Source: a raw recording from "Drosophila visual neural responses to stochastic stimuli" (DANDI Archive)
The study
The authors image neurons of the motion-detection circuit in the optic lobe of living Drosophila by two-photon microscopy while the flies view visual stimuli. They alter ion channel expression in single cell types to ask how the timing of the inputs to the direction-selective T4 and T5 cells affects speed tuning.

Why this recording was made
It is one of many, and comes from a female control fly with no manipulation listed; other flies in the collection express the sodium channel NaChBac in Mi1. Such recordings measure visual responses of Mi1, an excitatory medulla input to T4. The single panel shows axons of Mi1 neurons with GCaMP6f (brighter when calcium rises; 930 nm excitation). The clip is a 59.69 s excerpt (raw frames 5671-6450 of 10053), with 4 raw frames averaged per movie frame, about 0.31 s apart if the stated 13 Hz is right (the series header says 3 Hz). Frames appear already motion-corrected, so black margins and jumps can occur; 1 px smoothing, fixed contrast, low raw signal range. The stimulus during the clip and the scale are not stored; horizontal stripes or uniform background flicker are probably stray stimulus light. Orientation may be rotated or mirrored.

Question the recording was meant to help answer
How does calcium in Mi1 axons change over time during visual stimulation in a control fly?

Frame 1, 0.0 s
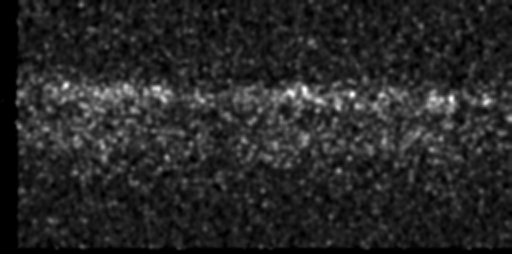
Mi1 neurons repeat once per visual column in the fly's medulla, so the row of terminals cut across here is a strip of the retinal map. From other work, photoreceptors drive L1, whose glutamate inhibits Mi1. Brightening quiets L1, releasing Mi1 to depolarize in a graded way, open voltage-gated calcium channels in its axon and release acetylcholine onto T4 dendrites in layer M10. T4 compares this input with differently timed inputs from neighbouring columns to compute direction. GCaMP6f reports the terminals' calcium, which lags and smooths the voltage. This control fly shows Mi1's native timing, against which NaChBac-expressing cells can be judged.

The axons now form a dim layer with one brighter, uneven edge, where compact clusters are separated by weaker gaps. These clusters are probably terminal boutons of single columns or small groups of them, and the fainter band alongside is probably a second level of the same arbors. The dark tissue on both sides fits the layer-restricted arbors of Mi1. Calcium looks low to moderate, but one frame cannot separate resting brightness, set by indicator level and bouton volume, from a response. With so few photons, individual specks cannot be read as active synapses; only changes shared across a cluster or the layer would be convincing.

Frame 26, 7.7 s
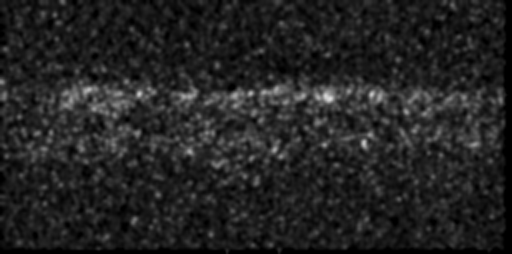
Mi1 terminals in different columns raise calcium briefly and at different times, and the largest relative rise comes in columns that are dim otherwise. From 1.2 to 1.8 s a group toward one end brightens to nearly twice its preceding level, then fades by 2.5 s. Near 5.2 s a compact cluster past the middle brightens. Within one or two frames it weakens, and a stretch of about two columns between it and the end group peaks at 5.5 to 5.8 s, at almost three times its usual level. The cluster past the middle rises once more at 6.8 s, together with terminals at the far end, and by 7.7 s the whole row is low again. In the end group and the stretch between, each rise spans both the bright edge and the fainter band beside it, which suggests that the band holds arbor of the same columns.

Local, staggered rises fit columns each sampling their own point in space. A uniform flash should lift the whole row together. From other work, Mi1 responds transiently to brightening, so light increments releasing these columns from L1 inhibition are a plausible cause. With no stimulus record and few photons, these remain candidate responses, although the end group keeps its position while bright, so displacement does not explain its rise.

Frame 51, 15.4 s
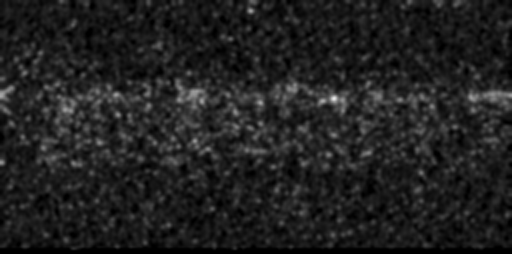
Two separate groups of Mi1 terminals raise calcium repeatedly, then fall back while columns beyond and between them brighten later. One is toward an end of the row, the other past its middle. Both are bright at 8.9 s, weaker by 10.2 s, and high again from 11.7 to 13.2 s; past the middle the boutons peak once more at 14.2 s. The columns between stay dim during these rises, so this does not look like one uniform flash, though the two groups overlap in time. Terminals toward the far end join at about 13.2 s, and the stretch between the groups reaches only about twice its low level at 14.8 to 15.4 s, after both groups have fallen. Probably each set of columns is released from L1 inhibition when brightening reaches its own part of the scene, giving T4 acetylcholine at different moments.

At 11.7 s the mid-row boutons brighten together with a patch of the fainter band beside them, which again suggests arbors of the same columns. The end group's climb near 11 s comes about ten seconds after its rise at 1.2 s, a first hint that the input repeats. A visual cause remains unproven, since the stimulus is not recorded.

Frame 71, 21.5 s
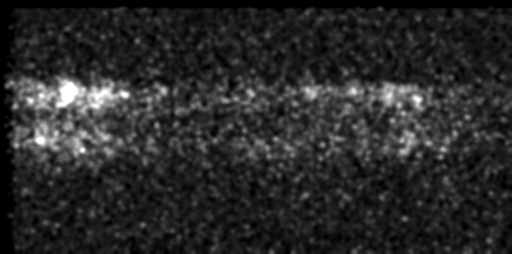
Mi1 terminals at one end of the row now undergo the strongest calcium rise so far, going from barely above the layer's dim level at 20.6 s to clearly raised at 21.2 s and intense at 21.5 s. A second group toward the other end rises more weakly, and the columns between stay low. Earlier, near 16.0 s, several groups including the stretch between the main ones were modestly raised; from 16.9 s the row was quiet for about four seconds apart from a slight rise at 18.2 s. The end group's new onset comes about ten seconds after its previous climb near 11 s, as expected if a stimulus repeats.

Both the bright edge and a second, parallel stratum light up, with a dimmer zone between, so Mi1 has two distinct levels of arbor here, probably of the same columns. Calcium entering both levels within a second fits graded depolarization spreading through each axon, probably after local brightening relieves L1 inhibition.

A similar sideways shift at 17.5 s brought no such rise, and the surrounding tissue stays dark, so lateral movement is an unlikely cause. A focus change remains possible, but it would not favour one end unless the tissue tilted.

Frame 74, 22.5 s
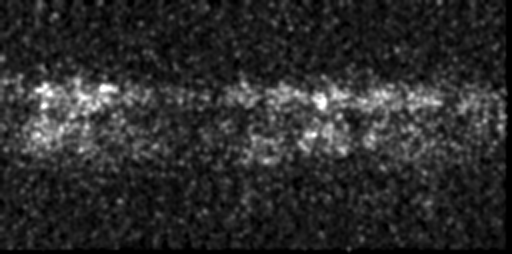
Mi1 calcium now recruits a second, broader set of columns while the first group begins to recover. The end group is still intense at 21.8 s, then weakens by 22.2 and 22.5 s but stays above its level before the rise. Across the dim gap, a long run of terminals that was weak at 21.5 s brightens within one frame, includes columns nearer the gap, and remains raised at 22.5 s.

The first group's decline probably combines Mi1's transient response, calcium clearance and GCaMP6f unbinding. The second group's rise probably reflects brightening reaching those columns slightly later. The gap columns never join, so nothing here shows a continuous sweep along the row; separate light increments, as in a patterned or stochastic stimulus, fit better.

Clusters in the second stratum lie roughly beneath active boutons, strengthening the case that both levels belong to the same columns. Opposite changes at the two sites argue against a uniform focus change, though tissue tilt could still contribute.

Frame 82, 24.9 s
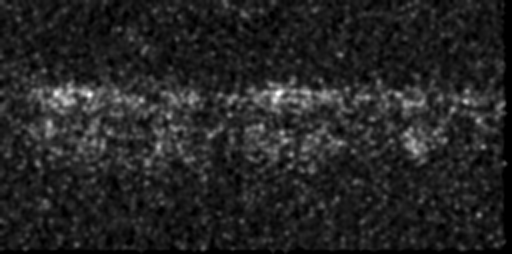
Mi1 calcium in the broader column group stays high for about two seconds, then drops quickly. Its boutons are bright from 22.8 to 24.0 s, but by 24.6 s they and the stratum beneath have faded. GCaMP6f alone should decay faster than that plateau, so calcium probably kept entering through continued or repeated depolarization. In other work, Mi1 answers a 5 s flash with a peak that settles to a plateau (PMC6845231), so a sustained component is plausible. The fall probably follows returning L1 inhibition as those columns darken, or adaptation, with calcium channels closing and calcium being cleared.

The end group is still strong at 22.8 s, is weaker by 23.4 s and remains slightly raised at 24.9 s.

At 23.4 s, fine vertical processes bridge the two strata beneath active boutons, the most direct sign yet that both levels belong to the same axons. The columns between the groups do the opposite of their neighbours: low during the peak near 22 s, they climb to about twice that level by 24.6 s. They therefore respond too, but later, as expected if they view a part of the scene that brightens later. The neighbours' fall starts by 24.3 s with little displacement, so a real decline in calcium is the simplest reading.

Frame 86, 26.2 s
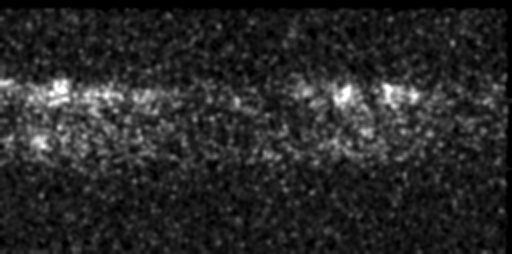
Mi1 terminals along much of the row brighten together at 25.2 s, drop back at 25.5 s, and partly recover before compact boutons in both main groups turn bright again at 26.2 s. The columns between the groups join at 25.2 s and reach their highest level since about 5.5 s, completing the late climb they began near 24.6 s; by 26.2 s they are dark again. The second stratum brightens with the boutons at 25.2 s, as expected if calcium rises throughout the same axons, whereas at 26.2 s it follows less clearly.

Such a shared, brief rise could reflect brightening across many columns, with L1 inhibition lifted and then restored, so that T4 receives acetylcholine over a wide area for a moment. Much of the signal is lost within about 0.3 s, but Mi1 can do this: in another control fly of this set the terminals lose a third to nearly half of a synchronous peak in one such step, and up to three-quarters at a response's end. The boutons at 26.2 s are bright although displaced, so displacement does not by itself dim them. Movement in depth cannot be excluded, but the fall does not require it.

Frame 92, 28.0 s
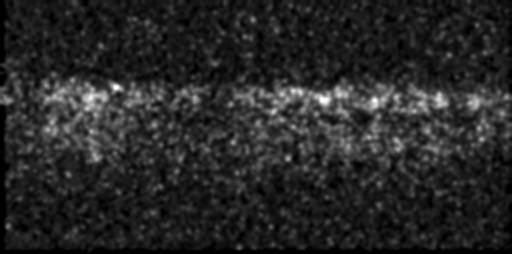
Mi1 calcium is high in both main groups at 26.5 s, falls along the row to a low at 27.4 s, then returns at 27.7 s in nearly all columns of both groups and at the far end. The second stratum dims and recovers with the boutons. At 28.0 s the far group is still raised, while the first end group is slightly weaker. Terminals nearer the gap now take part, leaving only a narrow dim stretch.

The rise at 27.7 s is the largest single step yet shared by the two groups, and it comes without a change in the tissue's position. Brightening probably lifted L1 inhibition from many columns at once, so that T4 receives acetylcholine over a wider area. The preceding fall takes about a second, a pace that calcium clearance and GCaMP6f unbinding can meet. Repeated rises and falls about a second apart fit an input whose local brightness fluctuates, as a stochastic stimulus would. The stretch that stays dim here brightened at 25.2 s, so its columns are labelled and responsive; they are probably not being driven at this moment.

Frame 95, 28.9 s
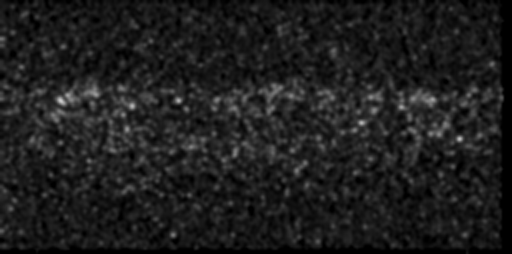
Mi1 calcium falls back along the whole row, bringing the broad rise that began at 27.7 s to an end after roughly a second. The boutons at both ends and past the middle are slightly weaker at 28.3 s, clearly dimmer at 28.6 s and only patchily above the layer's low level at 28.9 s. The second stratum fades with them, as expected if calcium is dropping throughout the same axons.

Unlike the abrupt collapses before, this decline takes several frames, a pace compatible with calcium clearance and GCaMP6f unbinding once calcium channels close. Its first step comes while the boutons stay recognisable and the tissue is nearly in register, which favours a real fall in calcium. The columns probably darkened, restoring L1 inhibition, or their transient response to brightening ran out; either would reduce acetylcholine release onto T4. The larger drop at 28.6 s coincides with a lateral registration jump, so movement out of focus may exaggerate it.

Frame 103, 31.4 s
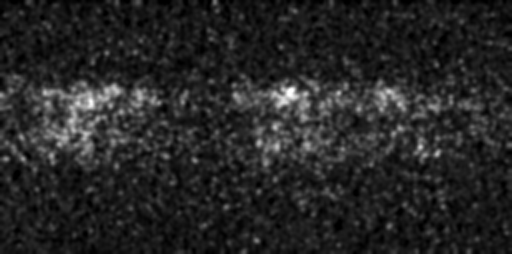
Mi1 calcium stays low for more than two seconds, then returns in two column groups together. From 28.9 to 31.1 s the terminals stay near the layer's dim level, apart from a few boutons past the middle that brighten modestly at 30.5 s and an end group slightly raised at 31.1 s. By 31.4 s both groups are bright in both strata, and in the end group also in the zone between, where the axon shafts probably run.

A rise within one frame is plausible for GCaMP6f, which responds faster to calcium entry than it decays. Brightening probably released both groups from L1 inhibition at nearly the same time, unlike the staggered onsets near 22 s. The columns between stay dark at both levels, as they did at the start of the rise near 21.5 s. The tissue barely moves during this step, so a focus change is a poor explanation. The onset follows the one at 21.2 s by about ten seconds, with a quiet spell before each, which strengthens the case for a repeating visual input.

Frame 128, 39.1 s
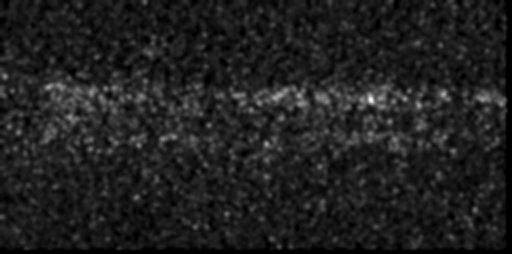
Mi1 calcium now stays high in both column groups for over two seconds, then falls to one of its lowest levels. After 31.4 s activity past the middle moves along the row: the cluster nearest the gap peaks at about 32.0 s, its neighbour at about 32.6 s, and a cluster farther toward the far end at 35.1 s, when those first two are dim again. GCaMP6f should decay faster than the whole plateau, so calcium probably kept entering during prolonged or repeated release from L1 inhibition, extending acetylcholine release onto T4.

The columns of the gap nearest the end group brighten from 33.8 to 35.4 s, as that group declines, so again they come last. Such ordered contrast between adjacent columns is hard to explain by defocus. It fits brightening that reaches neighbouring points of the scene in turn, the kind of timing T4 compares, though separate local increments could give the same order. By 36.6 s the row is low, probably because inhibition returned or the response adapted.

A weaker, more even rise at 37.8 to 38.2 s includes the gap and the far end; shared brightening could cause it. By 39.1 s it has mostly subsided, with the first end group slightly raised.

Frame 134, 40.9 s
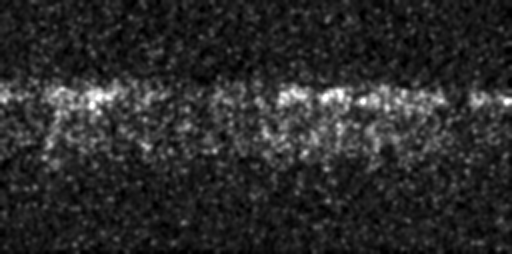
Mi1 calcium climbs in both column groups together, building over about a second instead of jumping in one frame. The terminals are low at 39.7 s, boutons in both groups brighten at 40.0 s, more columns join at 40.3 s, and after a slight dip at 40.6 s the boutons are brightest at 40.9 s. The second stratum is clearly raised by 40.3 s. There, a fine process links an active bouton to the deeper arbor, supporting the view that both levels belong to the same axons.

Calcium entry probably outpaced clearance for most of this second, as repeated or lasting brightening held L1 inhibition off these columns and kept acetylcholine flowing to T4. GCaMP6f also sums closely spaced calcium influxes, which could make the rise gradual.

The columns between stay weaker, as in the early part of the rises near 22 and 32 s. The tissue moves little through this climb, so its steps probably follow calcium more than focus. The climb starts about nine seconds after the one at 31.4 s but is weaker.

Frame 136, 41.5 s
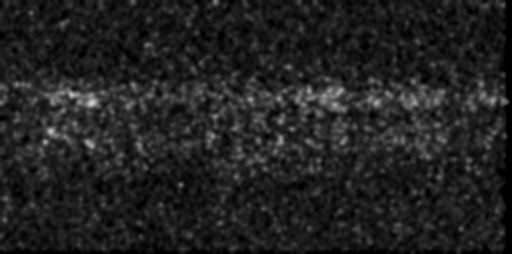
Mi1 calcium falls in both column groups at once, ending the build-up of the previous second. Boutons past the middle lose about half or more of their excess brightness by 41.2 s, with only a few compact spots still bright. At 41.5 s they form a weak, diffuse cluster. The end group falls by a similar share and is slightly lower again at 41.5 s.

The second stratum dims alongside the boutons, as expected if calcium is dropping throughout the same axons. Returning L1 inhibition, or adaptation, would close calcium channels at both levels and reduce acetylcholine release onto T4. Losing this much within about 0.3 s is quick but within the range of Mi1's GCaMP6f signal in another control fly. The signal stays low at 41.5 s, so this was not a one-frame blur, although a small shift at 41.2 s may have added to the first step.

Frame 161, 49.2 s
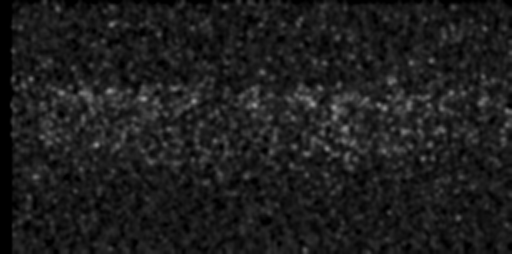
Mi1 calcium peaks in different columns at different moments, then falls along the whole row to one of its lowest levels. After a low at 43.1 s the first end group rises in both strata and is strongest at 44.0 s. The column beside it is strongest at 44.9 s, and the gap column next in line at 45.5 to 46.2 s, as the end group weakens. A compact cluster at the far end stands out at 46.8 s. At 47.4 to 47.7 s one cluster past the middle becomes the brightest of the interval, with weaker signal in the second stratum beneath it.

This changing order fits columns being released from L1 inhibition by separate local light increments, or by brightening that moves along the row toward the gap, each giving T4 a differently timed acetylcholine input. Neighbouring columns peaking about a second apart are hard to explain by uniform defocus.

Both main groups are moderately raised at 48.0 s with the gap dark. From 48.6 to 49.2 s both strata are weak and diffuse. The tissue is displaced during this low spell, which may deepen it a little, but returning inhibition over about a second is enough to lower calcium this far.

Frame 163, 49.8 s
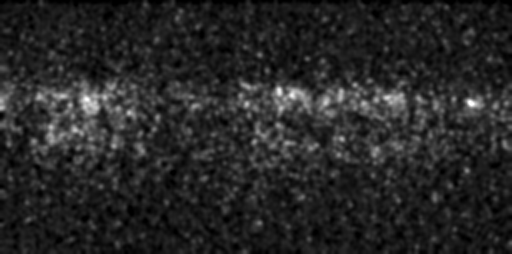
Mi1 terminals in both main column groups regain calcium together, ending the low spell that began near 48.6 s. They are still weak and diffuse at 49.5 s, then brighten within one frame by 49.8 s. The first end group rises in its boutons and the second stratum, while past the middle the boutons gain more than their deeper arbor. One compact terminal at the far end, where a cluster stood out at 46.8 s, is also bright.

Brightening probably lifted L1 inhibition from these columns nearly together, letting calcium enter faster than GCaMP6f could lose it and raising acetylcholine release onto T4. The tissue returned to its usual position at 49.5 s without any brightening, so the end of displacement is a poor explanation for the rise one frame later.

The same two groups rise here around a dim gap. The gap columns brightened at 45.5 to 46.2 s when the groups were weaker, so a difference in labelling or focal depth alone cannot account for the pattern; different receptive fields fit better.

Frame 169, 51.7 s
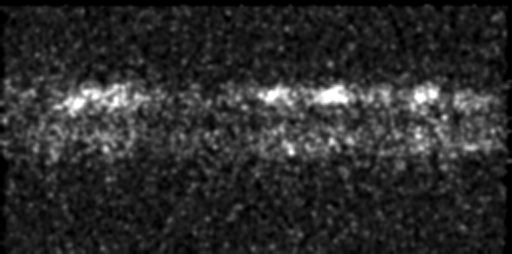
Mi1 calcium falls away along the row over about a second, then rebounds to one of its strongest peaks. Both groups weaken stepwise from 50.2 s and reach a low, diffuse level by 50.8 s, a pace compatible with L1 inhibition returning, calcium being cleared and GCaMP6f unbinding. Terminals stay low at 51.1 s, with a few boutons past the middle just visible. By 51.4 s boutons in both groups brighten, and by 51.7 s they are intense, with the second stratum clearly raised too.

The rise is not identical everywhere: one cluster past the middle is already bright at 51.4 s, whereas the compact cluster farther toward the far end is weak then and bright only at 51.7 s, with dimmer terminals between. This unequal timing fits light increments releasing separate columns from L1 inhibition at slightly different moments, so T4 would receive staggered acetylcholine input. The tissue moves only slightly, so refocusing is an unlikely main cause. The onset comes about twenty seconds after the one at 31.4 s and thirty after that at 21.2 s, again preceded by low calcium, as a repeating input would give.

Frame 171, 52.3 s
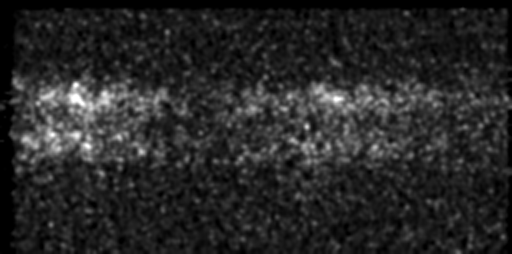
Mi1 calcium holds its peak for one more frame, then the two column groups part ways. At 52.0 s boutons past the middle are still intense and joined by neighbours toward the gap, while slanting processes link them to bright spots in the second stratum, again as expected if calcium is high through whole axons. By 52.3 s that group keeps one modest bouton, its second stratum has dimmed as well, and the compact far-end cluster has merged into the dim layer. The first end group stays raised, and its second stratum is brighter than at 51.7 s.

Returning L1 inhibition past the middle, with the end columns still released, could produce this split and leave T4 unequal acetylcholine input across the map. The affected boutons lose roughly half or more of their excess within about 0.3 s, which is fast but not too fast for calcium clearance and GCaMP6f unbinding in Mi1. The loss also comes with one of the largest shifts of the tissue, which would smear compact boutons, and tilt could spare one end. This single frame does not separate the two causes.

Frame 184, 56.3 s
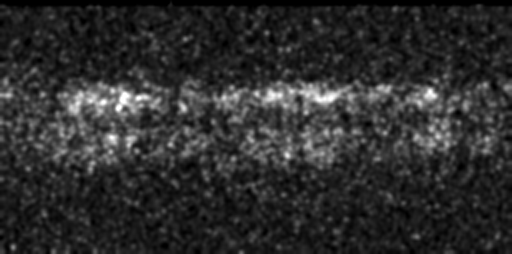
Mi1 calcium shifts from several columns to a few, then spreads more evenly along the row. At 52.6 and 52.9 s compact boutons in both groups are bright again, so the loss past the middle at 52.3 s was brief and movement probably contributed to it.

By 53.5 s one end-group bouton dominates, joined by a thin process to a bright spot in the second stratum. This is probably one axon with calcium raised at both levels. Past the middle, one cluster strengthens from 53.8 s, is intense by 54.5 s and stays so to 55.4 s beside dim neighbours, a contrast that fits local brightening giving T4 spatially restricted acetylcholine input. Its duration, nearly two seconds, needs continued calcium entry, as did the plateau near 23 s.

Most columns drop at 55.7 s and recover at 56.0 s. The end group's innermost column was strongest at 55.1 to 55.4 s, and at 56.3 s the rise reaches the gap columns in both strata and a far-end patch. Once more the gap responds last, after its neighbours have been active for several seconds, which fits brightening that arrives later in its part of the scene.

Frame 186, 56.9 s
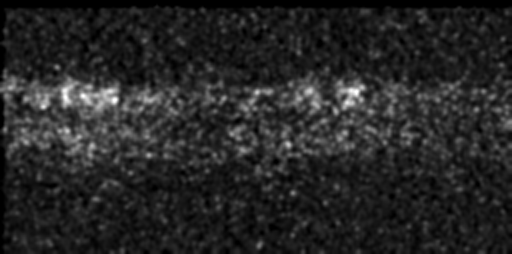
Mi1 calcium peaks across most of the row, then narrows to fewer columns. At 56.6 s the moderate rise of the previous frame grows: boutons strengthen in the first end group, in the long run past the middle and in separate clusters toward the far end, and the gap columns stay raised at about twice their usual level. The second stratum is patchily raised beneath the end group and the far-end cluster, as expected if calcium rises through the same axons. Shared brightening lifting L1 inhibition could do this, giving T4 acetylcholine input over a wide area.

By 56.9 s the first end group is still bright, but most of the run past the middle has faded, leaving one strong and one weaker cluster, and the nearer gap column has dropped too. Local return of inhibition could produce this contrast, as columns darken or adapt at different moments. The loss in one frame is within reach of calcium clearance and GCaMP6f unbinding in Mi1. The tissue is displaced here, which makes it uncertain which earlier cluster the surviving one is and may add to the loss.

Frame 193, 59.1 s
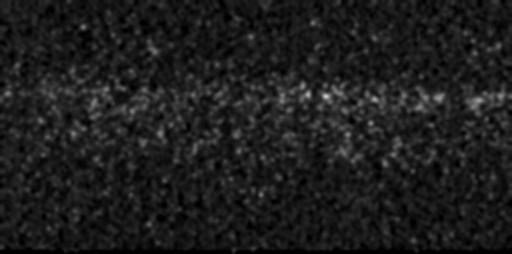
Mi1 calcium drains from the whole row over about two seconds. The end boutons are strong at 57.2 and 57.5 s, weaker at 57.8 s, low at 58.5 s and almost lost in the dim layer by 59.1 s. Their second stratum fades alongside, as expected if calcium falls throughout the same axons. This stepwise pace fits calcium clearance and GCaMP6f unbinding after L1 inhibition returns or the transient response runs out, leaving T4 less acetylcholine.

Past the middle, several separate clusters are visible at 57.2 s, but the group as a whole is no stronger than at 56.9 s, so the earlier loss there was probably a real decline. A few compact boutons remain at 58.8 and 59.1 s; their columns are otherwise near their lowest level, so they give no clear sign of continued drive.

The fall proceeds through frames with little displacement after 57.8 s, favouring a real decline. It closes about six seconds of activity that began at 51.4 s, much as the quiet spell after 28.6 s followed the activity from 21.2 s.

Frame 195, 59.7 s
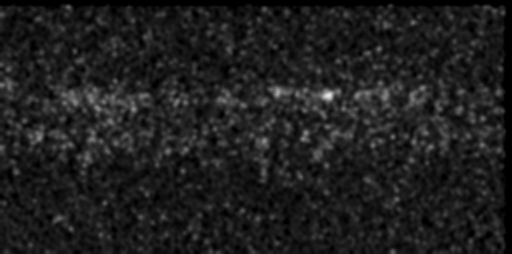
Mi1 calcium stays low as the clip ends, with one terminal past the middle standing out. The first end group is hardly different at 59.4 and 59.7 s from its level at 59.1 s; its boutons are diffuse and the second stratum holds only weak, patchy signal. The columns of the gap and the far end are dim too. Across the row calcium is about as low as in the quiet spells near 20, 29 and 49 s, so most columns are probably held under L1 inhibition or simply not driven, and T4 receives little acetylcholine from them. That the low level persists for three frames supports a real end to the previous activity rather than a moment out of focus.

Past the middle, several terminals are similarly modest at 59.4 s, then one compact bouton brightens by 59.7 s while its neighbours stay weaker. A local light increment could do this. However, the rise occupies only the final frame, is small when averaged over its column and has no clear counterpart in the second stratum, so photon noise or a slight change of focus is equally plausible.

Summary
Mi1 neurons, one per visual column, relay brightening to T4. From other work, brightening quiets L1, whose glutamate inhibits Mi1; Mi1 then depolarizes, calcium enters its axon, and acetylcholine is released onto T4 dendrites. GCaMP6f shows the calcium step here.

The bouton clusters are evenly spaced, as expected for one per column, and about eleven columns fit the row. Calcium rose in bouts separated by quiet spells near 17 to 21, 29 to 31, 36 to 39, 49 to 51 and 59 s. Strong bouts began at 21.2, 31.4 and 51.4 s, with weaker ones near 1, 11 and 40 s, so activity returned about every ten seconds. The end group and the group past the middle led most bouts, at 21.5 to 21.8 s with one frame between them. The two columns between were weaker but not silent: they peaked at 5.5 s, and at 25.2, 33.8 to 35.4, 45.5 and 56.3 s, usually after their neighbours. A second stratum rose and fell with the boutons, probably as arbor of the same axons.

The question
The movie answers this partly. Calcium in this control fly's Mi1 axons fluctuates in rises of about one to a few seconds, grouped into bouts that recur at about ten seconds. Some are shared by both groups (31.4, 51.7 s), others staggered (21.5 to 22.5 s) or local (35.1, 55.1 s). Four other recordings of the set, one from this fly, show the same ten-second recurrence, in control and NaChBac flies alike, so a repeating visual stimulus is the likely cause. Without the stimulus record, no latency or contrast preference can be given. Abrupt falls do not require movement: in another control fly Mi1 loses a third to nearly half of a peak in one 0.31 s step. Frames with large shifts are only slightly dimmer on average, though movement may enlarge single steps such as 52.3 s. Sampling at 0.31 s and few photons hide fast kinetics, and the clip contains no NaChBac comparison.

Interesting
First, the ten-second recurrence probably reflects a stimulus cycle, with the second-to-second rises inside each bout reflecting its local fluctuations. Confidence is moderate, since the fitted cycle explains only part of the variance. Aligning the traces to the stimulus file would settle it.

Second, the columns between the two groups were active about one to two and a half seconds later than their neighbours in five of eight bouts. They may view a point that brightens later, or the stimulus may move along the row; labelling or focus alone would not delay them. Confidence is moderate for the delay, low for its cause. Mapping receptive fields and presenting full-field flashes would separate these.

Third, calcium stayed raised for about two seconds or more (21.8 to 24.0, 31.4 to 34.2, 53.8 to 55.4 s), outlasting the expected GCaMP6f decay. In other work Mi1 calcium settles to a plateau during a 5 s flash (PMC6845231), so the cell may have a sustained component here, or its input may have repeated. Confidence is moderate for the plateau, low for the mechanism. Steps of different duration and voltage imaging would distinguish them.

